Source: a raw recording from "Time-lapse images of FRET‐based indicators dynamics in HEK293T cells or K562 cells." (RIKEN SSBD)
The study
The dataset collects time-lapse images of FRET-based indicators of clustered protocadherins, adhesion proteins involved in neuronal self-recognition. Separately transfected donor and acceptor HEK293T populations were mixed and imaged live 24 h later (Olympus FV1000 confocal, 60x).

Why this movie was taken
It is one of a series comparing original with optimized linkers and matched with mismatched protocadherin pairs. Here one population expresses mouse γB2 with mTurquoise2 (donor) in EC1, the other a γB2 chimera carrying EC2-EC3 of γA3, with Venus (acceptor) in EC5; linkers are optimized and both lack the intracellular domain. Top, cyan: donor, 405 nm excitation. Bottom, yellow: acceptor, excited directly at 515 nm, so not a FRET channel. Both panels show the same 27.6 x 7.2 µm field, in one plane. 60 frames, about 1.03 s apart, 0 to 60.9 s. Between frames 10 (9.3 s) and 11 (10.4 s), a brief 515 nm pulse was aimed at an undrawn 2.8 µm circle, about 26% from the left and 48% from the top of each panel, to bleach Venus. In this assay, donor brightening there would indicate FRET. Frames are lightly smoothed and enlarged 3x, with separate fixed contrasts and no drift or fading correction; the brightest pixels saturate in both channels. Temperature is unknown.

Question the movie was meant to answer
Does donor signal in the targeted spot change after the acceptor bleaching pulse, or not, for this γB2 and chimera pair?

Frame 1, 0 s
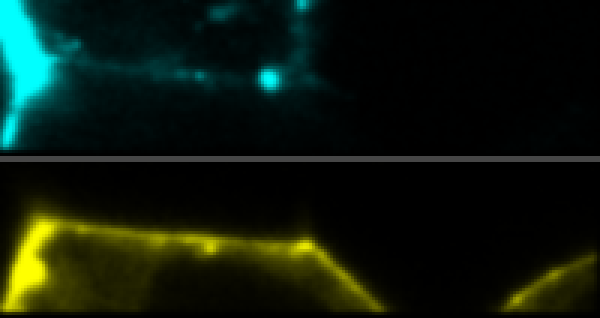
Two HEK293T populations meet here, each displaying a clustered protocadherin. In structural studies, these proteins bind across cells as antiparallel EC1-EC4 dimers, and matched proteins then assemble into extended contact zones (PMC8901172). EC2-EC3 carry most of the specificity, while EC1-EC4 adds less selective affinity (PMC5001838), so γB2 and the chimera carrying γA3 EC2-EC3 are probably a mismatched pair. Antiparallel binding would bring donor EC1 near acceptor EC5. Bleaching Venus would then relieve quenching of mTurquoise2 and brighten it, whereas unbound proteins should show no such rise.

Before the pulse, a γB2 donor cell borders a chimera-expressing cell along roughly 12 µm. The mTurquoise2 signal there is faint and patchy, apart from one bright punctum with no equally bright Venus partner, possibly a vesicle or a donor-only cluster. Venus lines the border about as strongly as it lines the acceptor cell's contact-free edge, so neither protein is clearly concentrated along the targeted border. Both are far brighter at the junction at the border's other end from the punctum. There γB2 alone is bright on the donor side, as matched γB2 cells might produce, but farther along strong γB2 and strong Venus line the same side of the acceptor cell. That stretch could be another mixed contact, with a third, brighter donor cell, and saturation hides the relative amounts. The target lies on the dim mixed border. Co-localization alone cannot establish binding, and endogenous adhesion molecules could hold these cells together without it.

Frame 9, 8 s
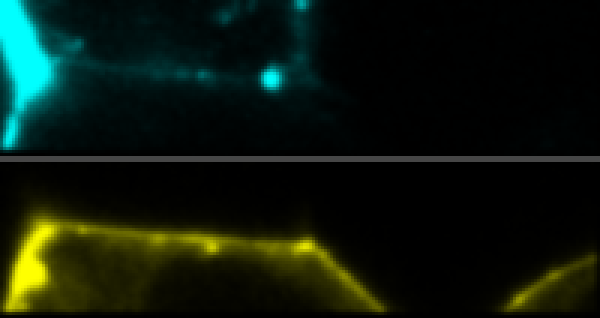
Before the pulse, the mixed border holds steady: Venus keeps its distribution along the chimera-expressing cell's edge, and neither protein builds up into a brighter contact zone. Eight seconds is short for protein recruitment, so this sets a baseline and does not test binding.

The donor cell is still active. Its faint mTurquoise2-positive bodies away from the border change shape and shift between frames, probably γB2 in moving vesicles or membrane folds. Small, dim spots also come and go just on the donor side of the border, including one at 7 s within the targeted region that is gone by 8 s. If these are vesicles crossing the focal plane, they could mimic a brief donor rise, so real dequenching should coincide with Venus loss and outlast such flickers. The bright punctum stays at the border, which suggests it is tethered or slow-moving, but does not settle whether it is a vesicle or a surface cluster.

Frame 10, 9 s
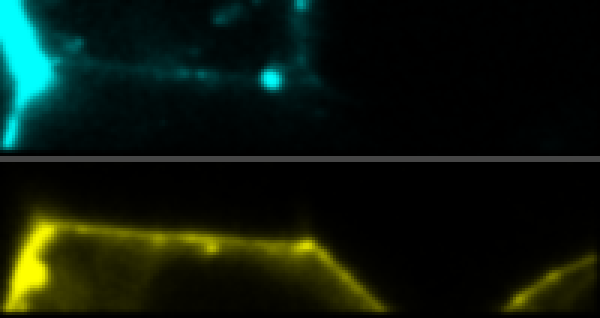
The mixed border has still not changed in this last frame before the pulse. Venus remains continuous along the chimera-expressing cell's edge, including the targeted stretch, so the acceptor is intact and any quenching it causes should still be in place. Its small bright patches keep roughly their positions, with only slight changes in outline, and no new contact zone forms.

On the donor side, the mTurquoise2 spot just inside the target's edge brightens by about a fifth from 8 s while its neighbour just outside dims slightly, and a faint spot appears just inside the donor cell. Because Venus has not been bleached, this cannot be dequenching. It probably reflects γB2-carrying vesicles or membrane folds moving through the focal plane, plus noise in a weak signal. The elongated body deeper in the donor cell also changes shape, which fits such movement. A FRET-related rise would have to exceed this flicker and persist.

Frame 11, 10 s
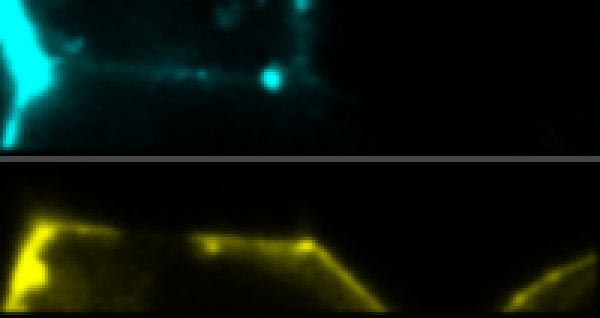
The pulse has destroyed Venus fluorescence along about 3.7 µm of the chimera-expressing cell's edge, leaving roughly a tenth of the signal at its centre, and the weaker Venus signal just inside that edge has dropped too. The chimera itself is probably still in the membrane, carrying a dark acceptor. The gap's ends are fairly abrupt and the Venus beyond them is largely intact, so little unbleached protein has diffused in within this first second.

Dequenching follows acceptor loss within nanoseconds, so any FRET-linked rise should already be present. The mTurquoise2 border in the target changes by only 1–2%, inside its 4% frame-to-frame flicker. Neither spot brightens, although one sits well inside the gap and the other at its partly bleached end. In this dataset's matched γB2 pairs, by contrast, the donor brightens by about a third in the first frame after the pulse. This gives no sign of close EC1-EC5 pairing, as expected if the pair is mismatched. The weak donor signal could still hide a rise of a few percent, or binding by a few molecules.

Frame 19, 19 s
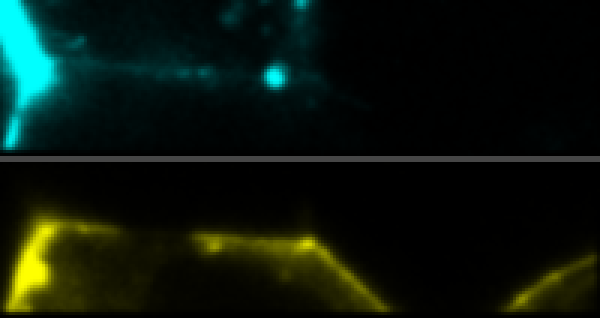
The membrane chimera is redistributing very slowly: nine seconds after the pulse, the Venus gap along the cell's edge is still about 3.7 µm wide, with ends hardly more blurred than at 10 s and no measurable refilling. A freely diffusing membrane protein (typically about 0.1 µm²/s or faster) should have visibly blurred those ends by now. Venus just inside the gap, by contrast, has regained more than half again of its dimmed level, so an intracellular pool, perhaps in the ER, does exchange. The surface chimera is therefore probably held in slow assemblies, perhaps through cis or residual trans contacts; because it lacks its intracellular domain, direct cytoplasmic anchoring is less likely. In a related γB4, removing that domain still allows ordered cis-trans assembly (PMC11830823). Slow exchange alone does not show binding to γB2.

With Venus still bleached, mTurquoise2 in the target shows no sustained rise. The spot inside the gap is about as bright as before the pulse, while the one at the gap's end is somewhat dimmer. The negative reading strengthens, within the limits of the weak donor signal.

Elsewhere, γB2-positive bodies keep shifting inside the donor cell, and a faint Venus spot appears beneath the acceptor cell's edge, probably a vesicle. The bright punctum only jiggles.

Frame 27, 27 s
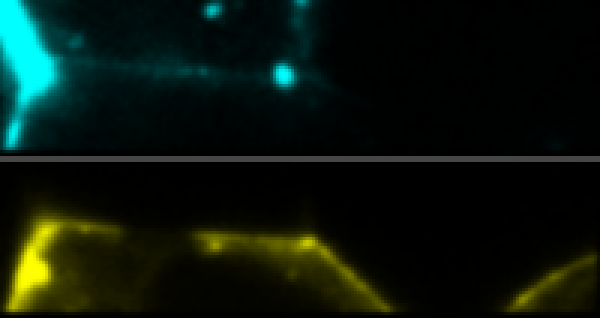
Bleached chimera at the membrane is still hardly being replaced: 17 s after the pulse, the Venus gap remains about 3.7 µm wide, its ends little changed since 19 s. The intracellular Venus just beneath it has meanwhile roughly doubled from its post-pulse low, so the slow exchange belongs to the surface protein, which strengthens the case for slow assemblies. Across the gap, γB2 still shows no sustained mTurquoise2 rise. The spot inside the gap and the one at its partly bleached end have both dimmed, by about a tenth and a quarter from before the pulse, the opposite of dequenching, so close EC1-EC5 pairing remains unsupported.

The bright γB2 punctum has now crept about 0.4 µm along the border, away from the target, while the chimera's patches and corner stay put. It is therefore mobile and probably not locked to those patches; a slow vesicle or a loosely held membrane cluster would fit.

Deeper in the donor cell, a dim γB2-positive body shifts and becomes compact and bright, mostly from 24 s. Vesicle fusion, compaction or entry into the focal plane could explain this. Far from the bleached stretch, it shows that donor brightening can occur without FRET.

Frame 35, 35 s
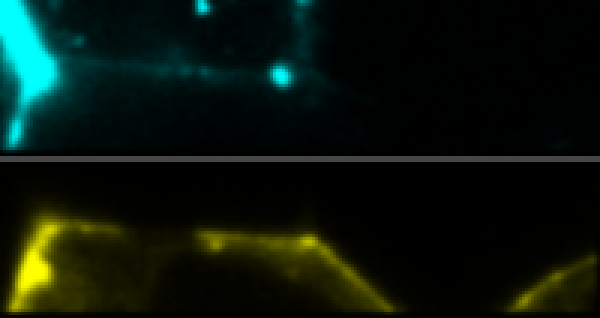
The surface chimera still scarcely exchanges along the bleached edge: 25 s after the pulse, the Venus gap remains about 3.7 µm wide, and the faint signal in it lies mostly inside the cell. Over this time, free diffusion at 0.1 µm²/s would spread molecules roughly 2 µm and refill nearly half the gap, so most of the chimera is probably diffusing far more slowly or is immobile.

γB2 gives no sustained mTurquoise2 rise opposite the gap. The spot inside the gap about matches its neighbour at the gap's end, but both are dimmer than before the pulse, while a faint haze on the donor side comes and goes. This again looks like flicker and slow fading, so dequenching remains unsupported.

The bright γB2 punctum shifts back toward the target by about 0.2 µm by 31 s, then partly returns, suggesting jiggling more than steady travel. The deeper γB2 body moves roughly 0.8 µm, partly leaving the field at 30–32 s, then comes back about 0.3 µm and lingers, as a carried or tethered vesicle might. The faint Venus spot under the acceptor edge dims but remains, probably shifting in focus.

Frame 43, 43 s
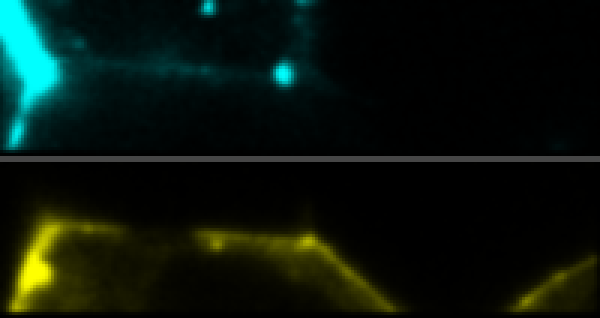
The chimera's bleached stretch still has not visibly refilled: 33 s after the pulse, the Venus gap is about 3.7 µm wide, flanked by the same patches, and the intracellular recovery beneath it has levelled off. The pulse probably also bleached membrane above and below this plane, so fresh surface protein would have to arrive mainly from the sides. That would slow recovery, but probably cannot alone explain such persistent ends, so slow or immobile assemblies remain the better guess.

γB2 again shows no sustained mTurquoise2 rise opposite the gap. The spot inside the gap and its neighbour at the gap's end remain recognizable but are now about a quarter and a third dimmer than before the pulse, and by 43 s the targeted one looks slightly more smeared. The donor-side haze varies as before. Close EC1-EC5 pairing therefore stays unsupported.

The bright γB2 punctum shifts by less than 0.2 µm and becomes rounder, fitting slow, restrained motion. The deeper γB2 body also only jiggles, with a net shift of about 0.25 µm, so it probably remains tethered.

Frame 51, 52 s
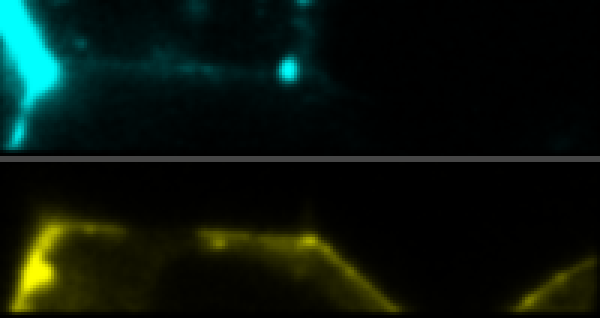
The chimera still holds its bleached stretch open 42 s after the pulse, with the Venus gap about 3.7 µm wide and no clear refilling at the membrane. Across it, γB2 shows no sustained mTurquoise2 rise: the spot inside the gap and its neighbour at the partly bleached end flicker but stay below their pre-pulse levels. By 52 s the haze extends slightly farther into the donor cell near the target, but it lies off the border and comes far too late for dequenching, so a membrane fold or vesicle drifting into focus is likelier. Close EC1-EC5 pairing remains unsupported.

The clearest change is deeper in the donor cell. The compact γB2 body stays until about 46 s, shifts slightly by 49 s, then largely disappears by 51 s, leaving faint signal nearby. A tethered vesicle that came free and left the focal plane would explain this; dispersal is possible. The border punctum shifts about 0.25 µm, but the Venus patches and border spots shift by up to roughly 0.1 µm the same way, so part of its movement is shared drift.

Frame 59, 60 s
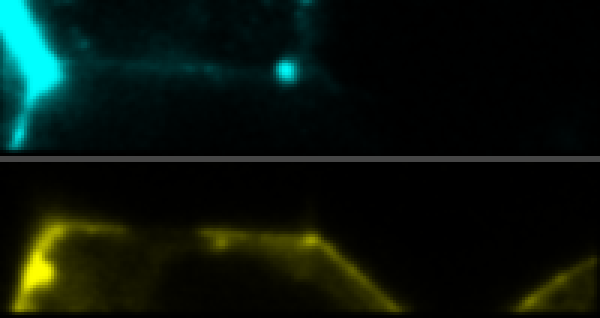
The γB2 and chimera pair gives no visible sign of FRET by the end of the recording. Venus is still missing from about 3.5 µm of the chimera-expressing cell's edge 50 s after the pulse, yet mTurquoise2 opposite it shows no sustained rise and is about a tenth fainter than before the pulse, as is the border on one unbleached side. The spot inside the gap and its neighbour at the gap's end both end fainter, and the donor-side haze that had spread by 52 s becomes more diffuse, as expected for membrane or vesicles shifting through focus. The result fits a mismatched pair, but the dim donor cannot exclude sparse binding or a geometry that transfers energy poorly.

The membrane shows no clear refilling. Diffusion at 0.01 µm²/s would have about doubled the blur of the gap's ends in 50 s, yet they stay nearly as sharp as at 10 s, so most of the surface chimera is slower than that or trapped. Venus along every edge, including the contact-free edge and the separate acceptor cell, has faded by about a third over the recording, probably from imaging bleaching or focus drift. The bright γB2 punctum moves only about 0.1 µm in this interval; its slow creep has carried it about 0.5 µm along the border relative to the chimera cell since the start.

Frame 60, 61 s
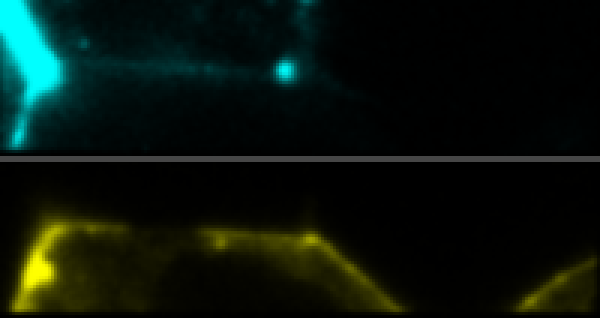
The γB2 and chimera pair did not visibly change in this last second, so the recording closes without a sign of FRET. Venus is still missing from about 3.5 µm of the chimera-expressing cell's edge 51 s after the pulse, with no clear refilling at the membrane, which again fits a surface chimera that is mostly slow or trapped. Opposite the gap, the mTurquoise2 spot inside the bleached stretch blends further into the surrounding haze while its neighbour at the gap's end stays recognizable. The haze looks marginally more even along the border, but this is no larger than the flicker seen before the pulse.

The donor cell's traffic continues: a small γB2 spot near the bright junction looks more compact as fainter signal beside it fades, probably a vesicle shifting through focus. The bright punctum barely moves.

For this pair, then, losing the acceptor brings no detectable donor rise, as expected for a mismatch, although the weak donor signal leaves sparse binding untested.

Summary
Clustered protocadherins typically bind across cells as antiparallel EC1-EC4 dimers, and matched proteins build dense contact zones. Here a γB2 donor cell borders a cell expressing the chimera, probably a mismatched partner. From 0 to 9 s, neither protein is clearly enriched along the targeted border: mTurquoise2 is faint and patchy, and Venus is about as strong there as on the contact-free edge.

By 10 s the pulse has removed Venus from about 3.7 µm of the chimera-expressing cell's edge. The membrane gap stays open with hardly blurred ends to 61 s, so most of the surface chimera is probably slow or trapped, while intracellular Venus just beneath it roughly doubles from its post-pulse low by about 30 s. γB2 opposite the gap shows no sustained mTurquoise2 rise, only flicker and slow fading. Venus along every edge also fades, by about a third over the recording.

The donor cell stays active. A deeper γB2 body becomes compact and bright by 27 s and largely disappears by 51 s, while a bright punctum creeps about 0.5 µm along the border relative to the chimera cell. The cells also drift by a few tenths of a micrometre.

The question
No: the donor signal in the targeted spot shows no detectable, lasting rise after bleaching. The 9 and 10 s frames are decisive, because Venus falls to about a tenth between them and dequenching would be immediate, yet the donor changes by only 1–2%, within its 4% flicker. In other movies of this dataset, the donor steps up by about a third for matched γB2 pairs and about a fifth for a matched chimera pair, while another border of this same mismatched pair changes by about 2%. The 19–61 s frames show no later sustained rise while Venus stays dark.

A rise of the matched size is therefore excluded at this border, which fits a mismatched pair. However, the donor is dim, so a rise of a few percent or sparse binding could be missed, and lack of FRET cannot prove non-binding.

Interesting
1. The surface chimera hardly exchanges for 51 s, although it lacks its intracellular domain and shows no clear enrichment or FRET at this border, while the intracellular pool beneath it recovers. Matched contacts in this dataset refill just as little, so matching does not explain the slowness. Cis assemblies, residual contacts through the less selective EC1-EC4 interface or crowding could hold it. Confidence is high that surface recovery is slow, low about why. Compare recovery at contact-free edges, and with cis-interface mutants.

2. Both proteins are far brighter at the junction at one end of the border, and farther along they line the same side of the acceptor cell. This could be matched γB2 cells meeting beside a second mixed contact with a brighter donor cell, but overlapping membranes or high expression could also explain it. Confidence is low. Collect unsaturated z-stacks with a membrane marker and cell-identity labels, and bleach Venus there too.

3. The γB2 punctum stays at the border with no equally bright Venus partner, and some of its movement is shared drift, while the deeper γB2 body disappears. These could be a tethered vesicle or surface cluster, and a vesicle leaving focus. Confidence is low. Label surface γB2 with an impermeant antibody and image endosome markers in fast z-stacks.

